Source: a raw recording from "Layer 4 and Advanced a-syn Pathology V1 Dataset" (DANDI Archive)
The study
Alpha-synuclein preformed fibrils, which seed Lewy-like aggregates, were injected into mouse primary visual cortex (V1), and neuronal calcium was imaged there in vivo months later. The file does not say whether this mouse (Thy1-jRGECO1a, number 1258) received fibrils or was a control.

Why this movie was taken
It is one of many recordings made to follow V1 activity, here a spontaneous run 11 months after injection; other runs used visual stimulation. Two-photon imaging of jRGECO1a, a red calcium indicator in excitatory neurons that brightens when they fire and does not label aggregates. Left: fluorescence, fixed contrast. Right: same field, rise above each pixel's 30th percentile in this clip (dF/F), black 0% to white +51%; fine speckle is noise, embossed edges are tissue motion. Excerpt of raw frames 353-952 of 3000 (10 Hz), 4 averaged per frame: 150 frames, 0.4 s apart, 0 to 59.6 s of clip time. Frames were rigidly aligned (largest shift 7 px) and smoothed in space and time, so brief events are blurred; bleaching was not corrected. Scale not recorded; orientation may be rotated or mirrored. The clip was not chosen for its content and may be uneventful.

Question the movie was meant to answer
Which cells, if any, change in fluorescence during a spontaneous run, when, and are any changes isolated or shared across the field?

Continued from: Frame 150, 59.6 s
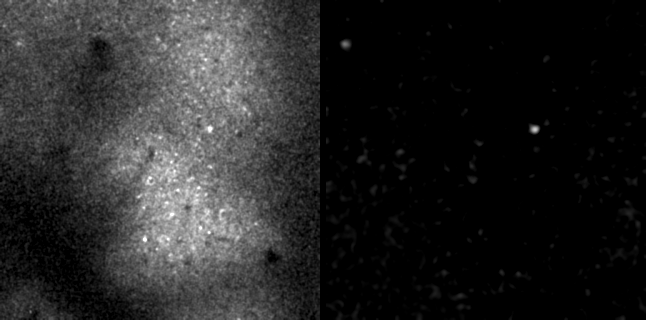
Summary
Excitatory neurons in this patch of mouse visual cortex fire spontaneously. Each burst admits calcium, which binds jRGECO1a and brightens the cell until pumps and exchangers clear it. Most activity was sparse: somata rose singly or in small groups for about one to three seconds, neighbours often at different times (0–12 s, 25–32 s, 48–54 s).

This was overlaid by shared rises in the haze of dendrites and axons. Three were strong, 16–23% above baseline, around 14.0–15.2 s, 21.6–23.2 s and 44.8–45.6 s. Weaker ones of 5–9% came at 0–1, 5–6, 8–10, 35–37 and 53.6–56.8 s. Probably common input, perhaps with arousal, overlapped with tissue movement: cell detail softened just before the first two strong rises and slightly during the third, but scarcely changed near 36 s. A minority of somata stood out and some outlasted the haze, as in the lower labelled area at 15.6 s and 23.6 s. The haze fell 2–4% below baseline after the strong rises and about 10% below from 58 s. At 59.6 s, two distant neurons brightened while almost everything else stayed low.

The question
The movie answers partly. Scattered excitatory neurons clearly change, mostly as isolated rises. The best cases stand far above a quiet or only modestly raised haze: a soma between the areas at 10 s, another there at 26.4 s that fired again at 54–57 s, a third at 29–30 s that rose again at 59.6 s, and the soma beside the streak at 54 s. The lower-area soma at 15.6 s, bright as the haze faded, is nearly as convincing.

Changes are also shared across the whole field near 14, 22 and 45 s, and weakly at other times. They are unlikely to be focus alone: the haze was still 11% up at 15.6 s when the usual plane had returned, the 36 s rise came in a sharp view, and a run from another mouse with almost no tissue shift shows shared rises of up to about 10%. How much is synchronous firing of somata is unresolved. Smoothing hides spike timing, and the animal's treatment is unknown, so nothing here bears on pathology.

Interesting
1. The same neurons are recruited repeatedly. The lower-area soma, a ring on that area's dim edge and a site between the areas brighten near 14, 22–24 and 45 s, the last with slight offsets. The two lower cells stay silent in the weak rises at 36 and 55 s. This could be an ensemble needing strong input, or a recurring plane shift exposing the same cells, although the lower soma and the between-areas soma also fire alone in sharp views. Test: volumetric imaging with a calcium-independent marker, comparing co-activity with shuffled timing.

2. Low states followed the strong rises, but their depth does not track the rise: the deepest followed a weak one, and the dip after 36 s was only 1.5%. Reduced synaptic input, dilated vessels or a change in collected light could cause them; bleaching could not act within a second. Average changes of only about 1% at running onset in GFP-labelled V1 cells (PMC12119086) suggest that blood flow alone is a weak explanation for the last. Test: label plasma, measure vessel diameter and record local field potential.

3. From 14 s on, shared rises peaked roughly every 8–14 s, possibly slow arousal fluctuations with body movement. Low confidence from five events. Test: record pupil, running and whisking over longer runs, and see whether stationary periods retain the rises.

